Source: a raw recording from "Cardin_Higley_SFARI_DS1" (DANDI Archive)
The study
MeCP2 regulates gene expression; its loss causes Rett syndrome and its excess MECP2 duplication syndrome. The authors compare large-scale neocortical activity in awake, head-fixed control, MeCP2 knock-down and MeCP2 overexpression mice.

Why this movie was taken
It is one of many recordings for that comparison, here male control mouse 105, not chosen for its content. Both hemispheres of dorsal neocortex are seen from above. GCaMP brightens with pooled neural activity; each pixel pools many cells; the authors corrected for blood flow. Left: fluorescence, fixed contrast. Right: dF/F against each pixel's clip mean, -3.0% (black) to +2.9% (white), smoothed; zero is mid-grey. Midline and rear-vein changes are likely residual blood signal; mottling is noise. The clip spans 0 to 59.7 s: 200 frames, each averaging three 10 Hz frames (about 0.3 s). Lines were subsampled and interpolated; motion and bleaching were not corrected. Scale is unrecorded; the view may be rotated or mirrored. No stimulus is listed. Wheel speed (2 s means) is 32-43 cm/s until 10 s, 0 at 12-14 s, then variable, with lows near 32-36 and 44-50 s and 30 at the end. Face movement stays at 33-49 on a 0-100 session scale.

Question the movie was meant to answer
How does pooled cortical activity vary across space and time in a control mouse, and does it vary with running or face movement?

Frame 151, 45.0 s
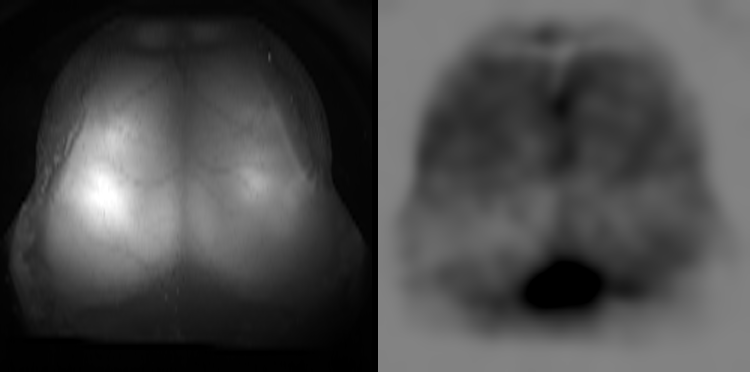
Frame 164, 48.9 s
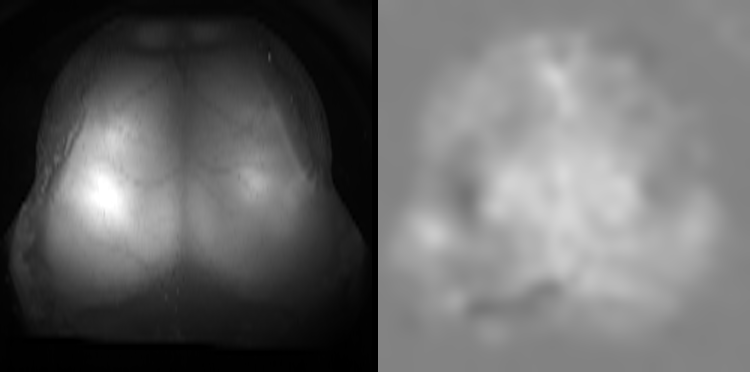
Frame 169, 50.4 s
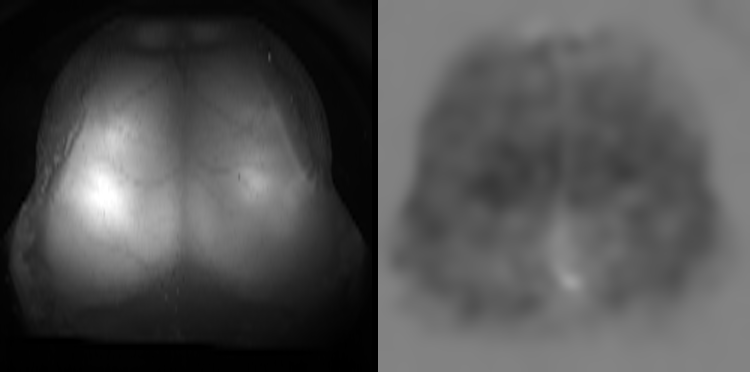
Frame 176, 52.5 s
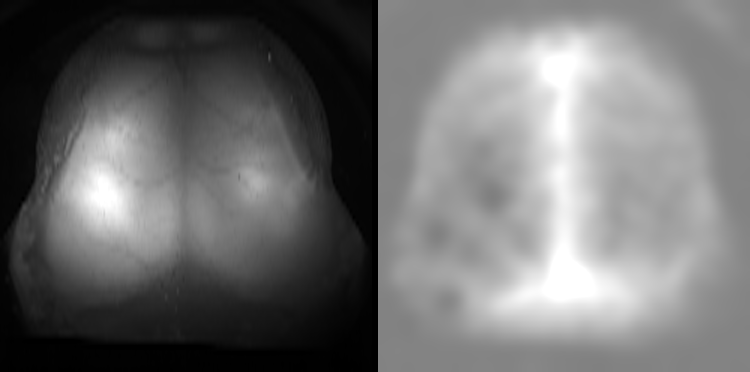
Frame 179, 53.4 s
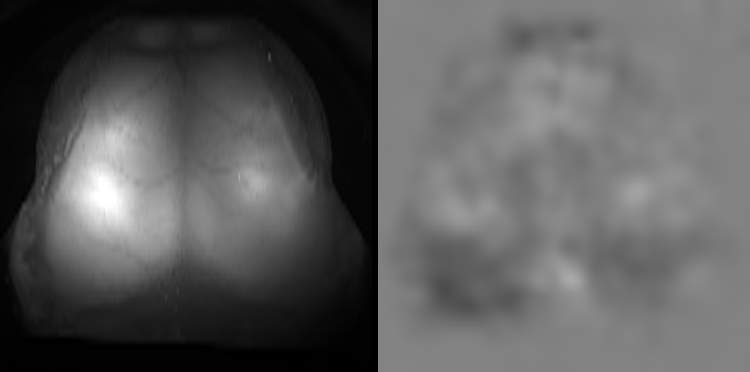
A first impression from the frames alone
Mirror-image sensorimotor sites switch from the lowest cortex to the highest within about 0.6 s, against the veins and with the wheel near zero. Seen: paired crescent-like lows at 45.9 s deepen into the global low at 47.1 s. By 47.7 s paired focal peaks lie at or just medial to those sites, while frontal cortex is still low and the sinuses are near their darkest. Known: homotopic limb and motor areas are linked through the callosum and co-activate in bimanual acts such as grooming. Inference: a suppression-then-release sequence, or a bimanual movement the wheel cannot register. The opposition to the veins makes this one of the cleanest probable neural events in the clip.

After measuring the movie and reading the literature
Paired cortex spots flip from dim to bright
Once in a one-minute recording, while a mouse had nearly stopped running, matching spots in the two halves of its cortex went from among the dimmest to the brightest cortex in about 0.6 s; a two-sided movement is the likeliest but untested cause, and nothing shows that the dip caused the flash.

Missing first: no violet channel, paw video, atlas or 10 Hz raw frames were available, so the cause and cortical area are untested. This is one event in one mouse.

At about 47 s, with the wheel near zero, two mirrored patches were among the dimmest cortex. Two frames (0.6 s) later the same neighbourhood held the brightest cortex on each side: -2.7/-3.0% became +1.4/+1.7%, while frontal cortex rose about 0.7%. A scan of all mirrored pixel pairs, free of hand-picked sites, gives the same clip-wide maximum for the bilateral local rise and high; the low itself is ordinary. There is no in-plane shift, the peak is wider than line interpolation would make, and it stays the clip maximum after regressing out both sinuses. I infer that the focal high is mainly neural. The swing is not purely so: at frame 158 the dip is brain-wide, and the veins partly recover in the same step.

The low has a plain context. In 3 of 3 stop-like episodes the rear sinus drops abruptly and the sites fall (circular-shift p 0.03). But the fine wheel link in this clip is not significant, and in other movies most of the raw link between site level and running vanishes after vein regression, remaining significant in 1 of 4. Local neural suppression at rest is therefore not shown.

The high resembles movement-related activity elsewhere: of 16 paired peaks in 4 of 5 other movies, 12 fall in bins with the wheel moving, and the same mouse shows a similar map with the wheel at zero. The event's bin reads -2 cm/s, the only negative value listed, perhaps a backward step. Against this, face movement is the clip's lowest then, and this clip's peaks do not follow face or faster wheel. A bilateral movement is preferred at about 55%; a motif without movement remains open.

Suppression then release is not supported. Only 1 of 5 lows here, and 0 of 29 elsewhere, led to a focal paired peak. None of the 16 clear peaks followed a deep low; at a looser threshold 3 of 26 did. Lower minima predict smaller, not larger, following peaks in 6 of 6 movies.

No source paper was found. The nearest opened paper, PMC9671502, reports calcium dips before self-initiated acts; bilateral limb motifs are also known (PMC7026117). What remains new is one fast mirrored switch.

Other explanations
1. Spontaneous bilateral sensory-type motif without movement, about 20%. For: such motifs are published and bilateral; face movement is low here; 4 of 16 other-movie peaks have the wheel bin at 0. Against: 12 of 16 have it moving. Not separable without video.
2. Pre-movement dip or causal rebound, about 7%. For: the largest rise follows the deepest low; calcium dips before self-initiated acts are published; level and next rise correlate negatively (-0.25 to -0.61, all 6 movies), as regression to the mean also predicts. Against: 1 of 5 main-clip lows and 0 of 29 elsewhere are followed by a focal peak, and a lower preceding 1.5 s minimum predicts a smaller, not larger, following paired peak in 6 of 6 movies (rho +0.20 to +0.62).
3. Residual blood, scattered light or out-of-plane motion producing the focal peak, about 13%; likely responsible for part of the frame-158 dip. For: brain-wide dip, background correlation 0.76-0.90, veins partly recover in the same step. Against: focal rise not shared by frontal cortex, survives vein regression, no in-plane shift. No violet channel to exclude it.

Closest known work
PMC9671502 (opened passages), the nearest: widefield calcium falls 3-5 s before self-initiated acts in a single negative phase; limb cortex is the most informative area. Same: dip before probable limb-related activity. Differs: trained lever pulls, averages, no blood correction, no single mirrored switch.
PMC7026117 (opened passages): spontaneous limb and whisker motifs, stated to be bilateral. Same: spontaneous bilateral limb-like activation. Differs: voltage dye, no preceding low or running stop.
PMC10120783 (opened passages): activation around starting and stopping; motorised stopping lowers activity below rest. Spontaneous stopping keeps walking-level increases, which goes against a low at stops.
PMC11931294 (opened passages): running onset quickly lowers blood volume in draining veins; the reverse would fit dark sinuses at stops, but offset was not seen in the passages read.
Left as new: only the single fast mirrored switch from near-lowest to highest during dark veins.

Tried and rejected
In-plane motion; display clipping (left panel used); vein regression (focal peak survives, a check, but most raw site-wheel links elsewhere do not); selected-ROI bias (high is the clip maximum, low is ordinary); repetition and threshold sensitivity; dependence of high on low (opposite sign to rebound); line-interpolation artefact (peak too wide). Not runnable: violet channel, paw video, atlas, 10 Hz raw frames. The pixel-pair scan in other movies was dominated by mask edges near veins and was not used for counts. Ten searches; several uninformative.

